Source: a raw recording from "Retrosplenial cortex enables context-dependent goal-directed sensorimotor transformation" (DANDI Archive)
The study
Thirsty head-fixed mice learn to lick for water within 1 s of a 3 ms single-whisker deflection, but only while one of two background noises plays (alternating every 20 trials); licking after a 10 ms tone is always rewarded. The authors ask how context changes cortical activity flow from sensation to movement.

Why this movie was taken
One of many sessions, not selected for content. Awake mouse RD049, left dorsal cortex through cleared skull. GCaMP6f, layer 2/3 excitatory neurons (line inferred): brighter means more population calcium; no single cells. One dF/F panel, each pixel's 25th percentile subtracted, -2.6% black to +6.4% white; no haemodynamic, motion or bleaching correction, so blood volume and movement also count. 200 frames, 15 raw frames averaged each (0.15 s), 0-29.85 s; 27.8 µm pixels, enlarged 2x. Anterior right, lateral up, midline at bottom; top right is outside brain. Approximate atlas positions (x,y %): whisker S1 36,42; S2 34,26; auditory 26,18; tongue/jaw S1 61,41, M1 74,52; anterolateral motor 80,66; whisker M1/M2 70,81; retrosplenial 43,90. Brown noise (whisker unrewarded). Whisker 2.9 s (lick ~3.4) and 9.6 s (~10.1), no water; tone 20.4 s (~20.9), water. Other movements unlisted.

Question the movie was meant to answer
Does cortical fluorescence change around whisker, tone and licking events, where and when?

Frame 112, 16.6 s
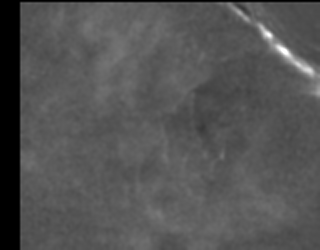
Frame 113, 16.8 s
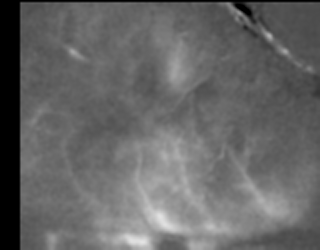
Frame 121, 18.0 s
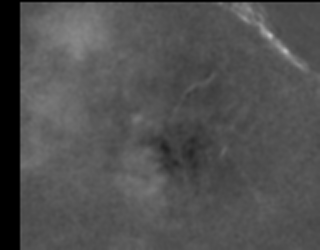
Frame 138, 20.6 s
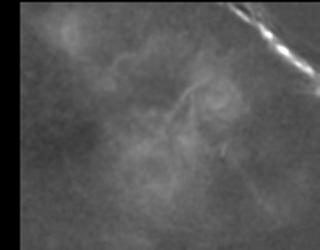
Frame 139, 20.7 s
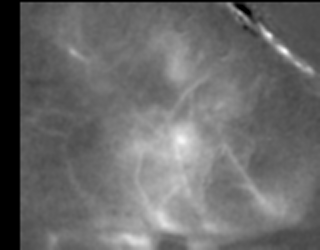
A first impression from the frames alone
The dimming at 18-19.5 s spares the arterial trunk, unlike the trunk-led events. At 18.0 s a branching dark patch opens in limb/trunk S1 while the feeding trunk is still lighter than tissue, and at 18.8 s the trunk remains a faint light line inside a dim area. At 11.3-11.6 s and 22.2-22.8 s the trunk darkened first and most. A similar trunk-free dark patch lies in limb/trunk S1 at 8.4-9.3 s after a long bout. This questions the reading in the notes of arterial dilation near 18.5 s. The tissue may instead have lower spiking after the burst, or local dilation of fine vessels without upstream recruitment. There may be two modes of post-burst dimming.

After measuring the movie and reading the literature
One dark patch mostly spared the main vessel
In one of seven dark episodes measured in one awake mouse, a blood-vessel-shaped shadow appeared mainly in the far branches of a surface vessel tree and hardly in its main stem; why is not known.

Deciding tests could not be run: there is no haemodynamic channel, no vessel diameter and no raw image for motion correction. The repeat test was negative: none of three bursts in the other movie of this mouse showed the pattern at onset. What follows rests on 1 of 7 events.

When cortex has been active, local arterioles dilate and the extra blood absorbs light, so uncorrected fluorescence shows dark branching shadows. The first reader noticed that one shadow, at 18-19.5 s, spared the stem that darkened in other events.

That observation holds, with narrower wording. Measuring the vessel centre against its flanks, the distal limb segment fell from +0.49 to -0.55%, mid trunk from +0.21 to -0.06, and proximal trunk did not fall (+0.14 to +0.28). In three other events all segments darkened. The limb pattern is the 11.5 s vessel pattern at 69% strength, against 28% or less around the trunk. Raw trunk brightness does fall with the tissue beside it, so the trunk lacks a strong shadow of its own; it is not bright. Frame averaging and baseline subtraction cannot produce a difference lasting several frames. Movement is less well excluded: an edge proxy was nearly steady but above its reference value, and whole-field correlation with motion frames (0.39-0.48) is not far below the vessel correlation (0.60).

The interpretation is partly right. The vessel-shaped limb pattern points to blood near 18.5 s, so it does not remove the vascular reading and makes lower spiking a poor main cause; a contribution to the diffuse part remains possible. GFP controls show branching darkening by eye. That other events were led by the trunk is not supported: lingering limb calcium delays the raw fall, and in local contrast the order is inconsistent within about 0.3 s. The 8.4-9.3 s patch is largely diffuse and follows a longer darkening.

Why the trunk was spared is untested. A smaller burst is one possibility: its limb integral was 1.57 %·s against 4.7-8.4 for five full-tree events. However, the burst just before the full 22.5 s event was 1.48 alone (3.54 with the one preceding it), and a 1.96 burst near the end had given no dip when the clip ended. I give graded recruitment about 30%, and mainly distal blood darkening in this event about 65%.

The source-paper passages found do not discuss this. The nearest opened paper shows dilation spreading from arteriole to upstream artery in awake mice; others show that pial dilation is separable and timing variable. What remains is one modest case, and a caution against reading the dip as neural inhibition.

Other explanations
1. Lower spiking after the burst as the main cause, about 10%; a contribution to the diffuse part is not excluded. For: limb tissue between vessels falls to about -1.0. Against: limb-window vessel match, branch pixels about 0.6 below between-branch tissue, branching darkening with GFP.
2. Displacement residue shaping the light trunk line, about 12% as main cause. For: a bout moved the field just before, edge proxy above its reference value, whole-field motion correlations nearly as high as the vessel one. Against: proxy nearly steady while the patch deepens and fades; limb-window match.
3. Trunk dilation masked by calcium or recovering tone, about 8%. For: proximal contrast rises to +0.46 at 19.2-19.5 s. Against: larger bursts, with more calcium, show trunk darkening.
4. Two discrete modes, about 5%. For: trunk slope 0.28 against 0.81-1.18 in the other six events. Against: 1 event, intermediate mid-trunk value, some late phases look similar.
5. Venous or deeper origin of the limb pattern: untested. Continuity with the trunk at 11.5 s argues against a separate venous tree.

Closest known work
NEAREST OPENED: PMC7481125 (passages), awake mice, OISI/OCT: whisker-evoked haemoglobin rise and dilation spread from arteriole to upstream pial artery at about 1.6 mm/s. Same: branch and upstream responses are distinct. Different: controlled 0.3 s stimulus, measured diameters, upstream artery recruited. What is left as new: one self-generated burst with weak or absent trunk darkening, without diameters.
PMC6286957 (opened, passages): anaesthetised rats; a gap-junction blocker cuts pial dilation from 7.0 to 3.2% and spares penetrating arteries. Same: local and upstream dilation are separable. Different: pharmacology, anaesthesia.
PMC8270975 (opened, passages): onset times vary across compartments of individual arbors in mouse barrel cortex. Same: no fixed order. Different: two-photon, single-whisker stimulus.
PMC12119086 (opened, passages): GFP fluorescence in behaving mice varies inversely with vessel cross-section. Same: supports occlusion. Different: no trunk/branch comparison in the passages read.
PMC12337775 (abstract only): endothelial gap junctions enable long-range dilation spread. PMC9780254 (abstract only): dilation progresses as stimulation is sustained. Neither was opened.

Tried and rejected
Raw ROI traces alone: misleading, because the trunk falls with its flank and distal calcium delays the limb fall. 'Trunk darkened first': not supported in local contrast. Onset order at 0.15 s: not resolvable, and contaminated by movement. Burst size as the cause: only weakly supported once single bursts are listed. Search for an independent distal-only onset: none in 3 bursts. First script for the second movie failed on a library argument and was rerun. Formal trunk/branch test in GFP controls: not done; trees differ and parts are saturated.

